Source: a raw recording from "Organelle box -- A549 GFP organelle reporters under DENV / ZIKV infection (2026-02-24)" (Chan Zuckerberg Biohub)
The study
Live A549 human lung adenocarcinoma cells, each well carrying one GFP-tagged organelle marker (MAP4, TOMM70, VPS35, ATG101, RAB11A or PEX3), were imaged in 3D every 6 hours on a spinning-disk confocal under four conditions: two uninfected replicate wells, dengue virus and Zika virus. The collection allows organelles and cell form to be compared across these conditions.

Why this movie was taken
It is one uninfected control field, well B6, of the PEX3 set (17 control fields in wells A6 and B6, 9 dengue, 9 Zika). Left panel: GFP-tagged PEX3, a marker for peroxisomes, as a maximum projection that may not span the whole cell depth; it is reduced in size and shown at gamma 0.7 with fixed contrast, and the brightest parts can saturate. Right panel: the same field in label-free phase, one plane, reconstructed from brightfield. Scale 0.352 µm per pixel. There are only 4 frames, at 0, 6, 12 and 18 h after the first, so cells can move, divide or detach unseen between frames. Bleaching, drift and focus are not corrected. Virtual-stain channels are not shown. The field was not chosen for what it shows.

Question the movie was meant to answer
Without virus, do the PEX3-GFP signal, its distribution in the cells, and the number, shape and arrangement of cells change over 18 h, and if so how?

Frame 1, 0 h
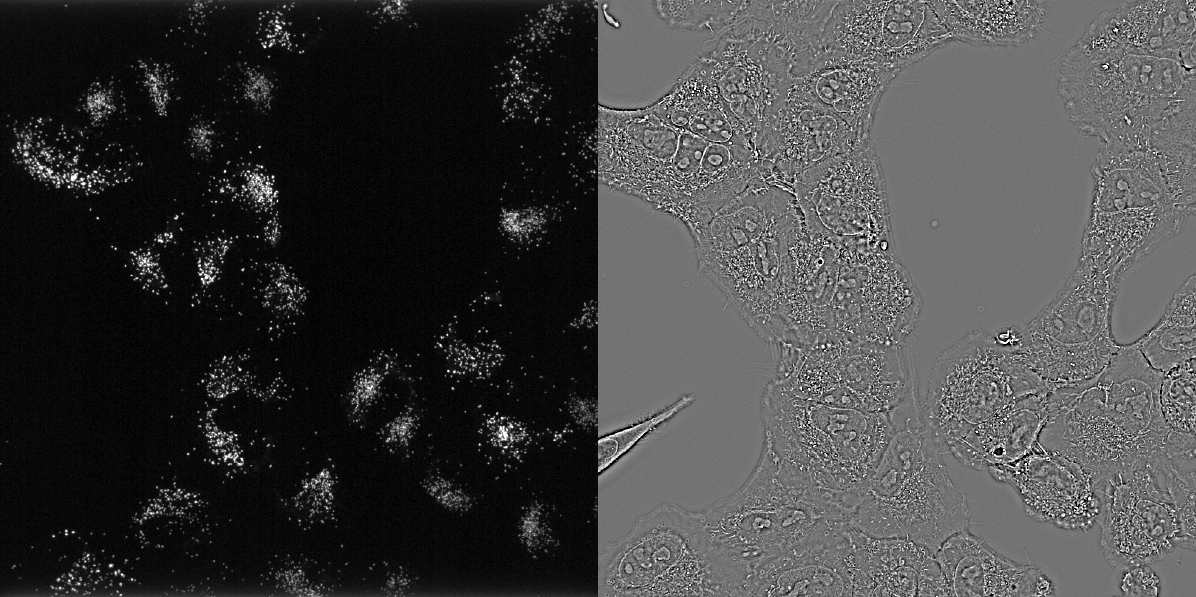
These A549 cells are a lung epithelial cancer line, growing as islands with about a third of the substrate still bare for spreading and division. Each carries PEX3-GFP, which marks the peroxisome membrane. PEX3 docks the chaperone PEX19 so that other membrane proteins can be inserted, and peroxisomes then break down very-long-chain fatty acids, handle hydrogen peroxide, make ether lipids and host antiviral MAVS signalling. Cells maintain the pool by growth and fission, new formation and pexophagy, and move peroxisomes along microtubules. In other work, dengue and Zika capsid proteins bind PEX19 and peroxisomes are lost, although a Zika capsid that cannot bind PEX19 still lowers their number in A549 cells [PMC8874546]. This uninfected field sets the baseline for loss or rearrangement.

At 0 h the peroxisome population looks well formed: the marker sits in many separate puncta with little cytosolic haze, as expected if PEX3 is being inserted properly. The puncta crowd beside the nucleus, often as a crescent around its dark outline, and thin outward, probably reflecting microtubule organisation and the thicker cell centre. Marker brightness varies between cells, through expression, peroxisome number or projection depth. The phase image shows mostly flat, spread cells with clear nuclei and nucleoli, plus a lone spindle-shaped cell. Two islands flank a wide channel but already touch through thin lamellae at its narrow lower part. I see no clear mitotic figure or widespread death.

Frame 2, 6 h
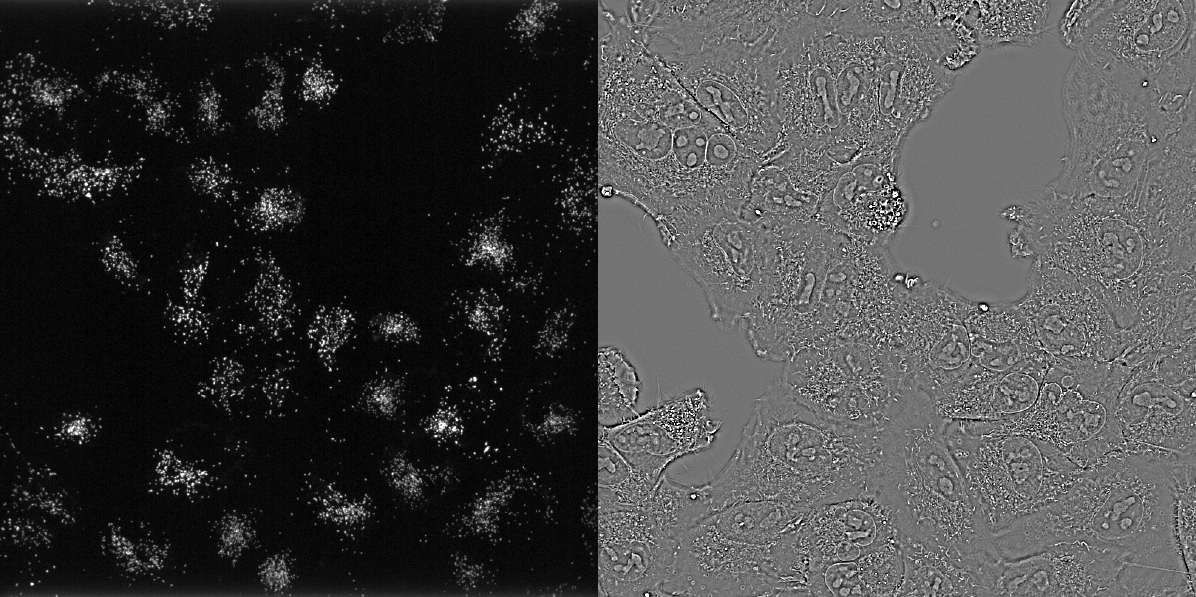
The cells are filling bare substrate, which falls from about 31% to 13% of the field. They broaden the narrow lamellar contact that already linked the two islands, so the long channel shrinks to a bay, and the open area on the far flank of one island roughly halves too. Flattening alone does not explain this: peroxisome pools rise by roughly 20 to 30%, about as much as the covered area, so cells were probably added by division or by entry from outside while others spread and migrated. No mitotic figure is visible, and six hours can hide one. The lone spindle cell is no longer recognisable: it may have moved off or spread among the granular cells now there.

Peroxisomes were carried along with this rearrangement and not lost. PEX3 still sits in discrete puncta with little haze, so its insertion and membrane retention appear intact. Most pools remain beside nuclei, though some are looser, probably following cell flattening and microtubule layout. One cell region has a few larger, brighter spots, one of them on a smooth round body about 4 µm across next to a lobed nucleus; clustered peroxisomes, peroxisomes in a vacuole or overlap in projection could explain them. A cell at the bay's edge has a coarse, vesicle-rich patch that coincides with its peroxisome pool, beside nuclear outlines with nucleoli. The vesicles therefore probably belong to a living cell, perhaps as lysosomes or lipid stores, and are unlikely to be debris.

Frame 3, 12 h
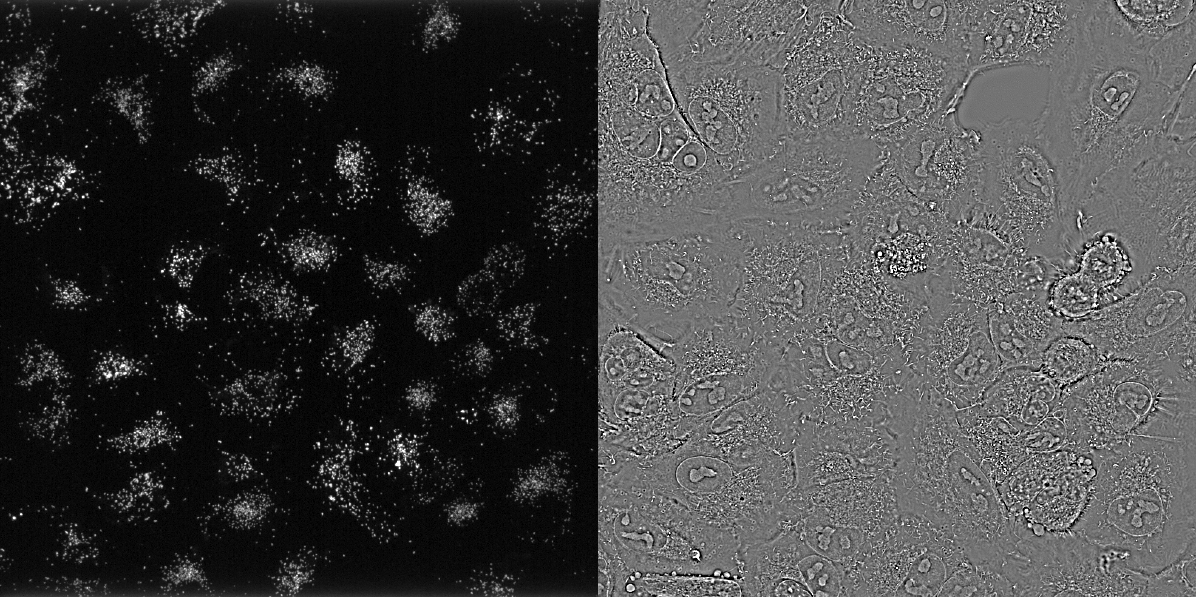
The sheet has almost sealed, with bare substrate down from about 13% to 2% of the field. Cells advanced from both sides into the bay, leaving one small gap near its upper end, and the smaller bare area on the opposite side has also filled. Spreading and migration continue, but added cells are now a likely part of it: peroxisome pools rise by roughly 10 to 25%, at least about as much as the newly covered area, through division, entry into the field or both. Two rounded cells pressed together look like daughters just after cytokinesis, although their blebbed margins would also fit two cells rounding up under stress. Nearby, a small round cell and a large granular one may be preparing to divide, finishing division or detaching.

PEX3 remains punctate with little haze, so the pool is being maintained as cells crowd together. Most pools are compact beside nuclei, while a few broader cells keep theirs scattered. The rounded pair's puncta are dim and scattered through both cell bodies, perhaps because the cells reorganised their microtubules for division or because their height exceeds the projection. What looks like the same vesicle-rich cell is now inside the sheet. Its vesicles and dense peroxisome pool occupy the same place, with nucleoli visible alongside, which argues against debris but does not settle the cell's health.

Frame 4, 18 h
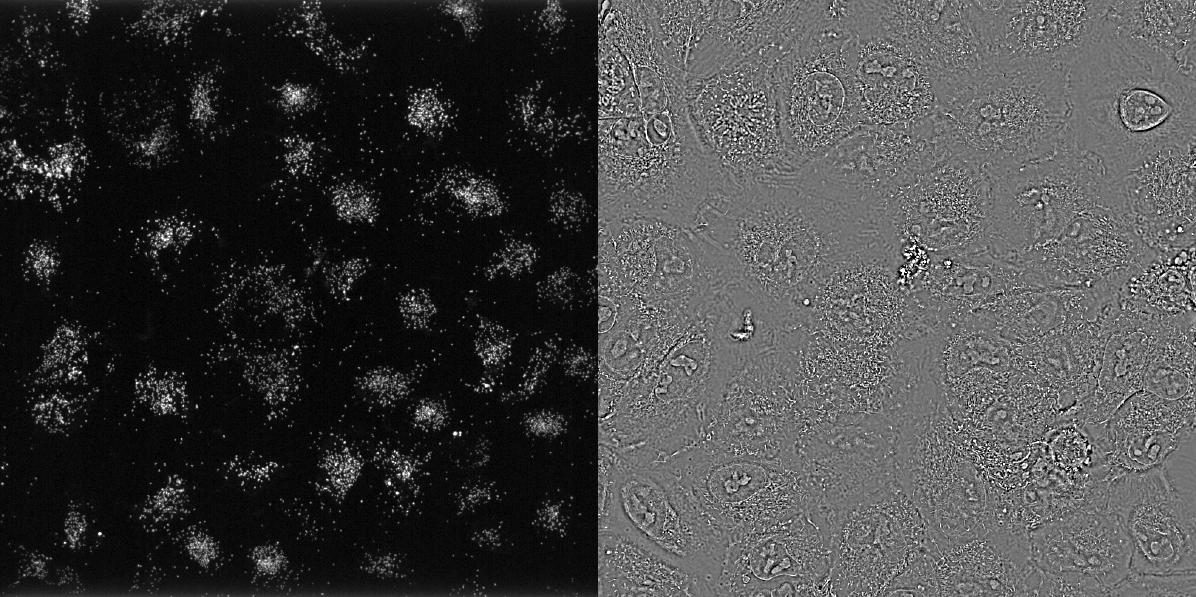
The sheet has sealed: neighbouring cells spread over the last gap near its upper end, leaving no obvious bare substrate, and the number of peroxisome pools hardly changes. The rounded pair is gone from its place and flat cells now lie there. That could mean daughters re-spread after division, but a rough, blebbed body with similarly dim, scattered PEX3 now lies about 25 µm away at the field's edge, so the pair may instead have moved and stayed rounded. One broad cell beside the former gap now shows a sharply rimmed, raised body around its nucleoli, perhaps starting to draw up.

Peroxisomes remain discrete PEX3 puncta at about the same number per covered area, so the uninfected cells are maintaining the pool through crowding, with no general loss or shift to cytosolic haze. Individual puncta have dimmed by about a fifth since the start, which bleaching, focus or diluted marker could cause. Most pools still sit beside nuclei. Near the centre, two neighbouring broad pools stay thinly spread, the upper around a dark nuclear area, much as at 12 h.

A few cells may be failing. Where the vesicle-rich cell lay, there is now a compact granular cluster with only faint, blurred PEX3. The cell may have died, or it may have left or shed the vesicles while keeping its peroxisomes, since intact neighbours hold dense pools close by. The large granular cell also appears smaller and rougher, possibly detaching. These losses look local within an otherwise healthy sheet.

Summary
These uninfected A549 cells spread, and probably divide, into bare substrate while keeping a stable population of peroxisomes. PEX3, which helps insert other peroxisomal membrane proteins, marks these organelles as separate puncta. Growth and fission, probably balanced by pexophagy, would have to maintain the pool as cells multiply, though the movie resolves none of these steps. At 0 h about 31% of the field was bare: two islands flanked a channel but already touched at its narrow lower part, and most cells gathered their peroxisomes beside the nucleus. By 6 h the contact had broadened and 13% was bare. By 12 h one small gap remained (about 2%), and a rounded pair suggested a recent division. By 18 h the sheet had sealed; flat cells occupied the pair's place, but the pair may have moved to the field's edge. Cells migrated and spread, but flattening alone did not close the sheet: peroxisome pools rose about 1.5-fold, mostly by 12 h, as covered area rose 1.4-fold, so division or entry from outside added cells. Pools moved with their cells, staying punctate and mostly juxtanuclear. A vesicle-rich cell had become, or left behind, a compact granular cluster by 18 h, and its fate is uncertain.

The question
Partly. Without virus, PEX3 stayed punctate in all four frames with no rise in cytosolic haze, and most pools remained beside nuclei. Detected puncta rose from about 2,000 to 3,300, but per covered area they changed little (68 to 78 per 1,000 µm²), and their local crowding did not change. Individual puncta dimmed by about 20%, and by 13 to 21% in three other control fields, so this is shared drift in the measurement or in the cultures, such as bleaching, focus or diluted marker, and not loss peculiar to this field. Some cells scattered their puncta more widely, mainly broad, flat ones. Cells changed from two barely touching islands to a confluent sheet, as the other controls also did in part or in full. Growing cell number is supported by the pool count (about 36, 47, 58 and 57), though a pool is not exactly one cell. Peroxisome number or PEX3 level per cell still cannot be judged, because overlap, projection depth, saturation and bleaching could alter the signal. Comparison with virus needs matched counts in those movies.

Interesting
First, a compact group of several nucleus-like bodies persists in one island from 0 to 12 h, with two or three still visible at the field's edge at 18 h, beside an unusually bright PEX3 crescent at 0 and 6 h and a bright pool later. It may be a multinucleated or polyploid cell with an enlarged peroxisome pool. I am moderately sure the bodies persist, but less sure they share one cell. DNA and membrane stains with 3D peroxisome counts would test this.

Second, a few larger, brighter PEX3 spots recur in one region at 6, 12 and 18 h. At 6 and 12 h some lie on or beside a smooth round body about 4 µm across near a nucleus, perhaps a vacuole or a micronucleus. They could be clustered or enlarged peroxisomes, or peroxisomes in lysosomes. Confidence is low, since overlap is possible and identity is untracked. Frequent 3D imaging with DNA, PMP70, catalase and LAMP1 would separate these.

Third, the vesicle-rich cell kept its peroxisome pool in the same place as its vesicles at 6 and 12 h, before a compact cluster almost without puncta appeared at 18 h. Either peroxisomes persist until late in cell failure, or a living cell parted from its vesicles and kept its peroxisomes. Confidence is low; tracking every 10 minutes with a death dye and a lipid or vacuole marker would test it.

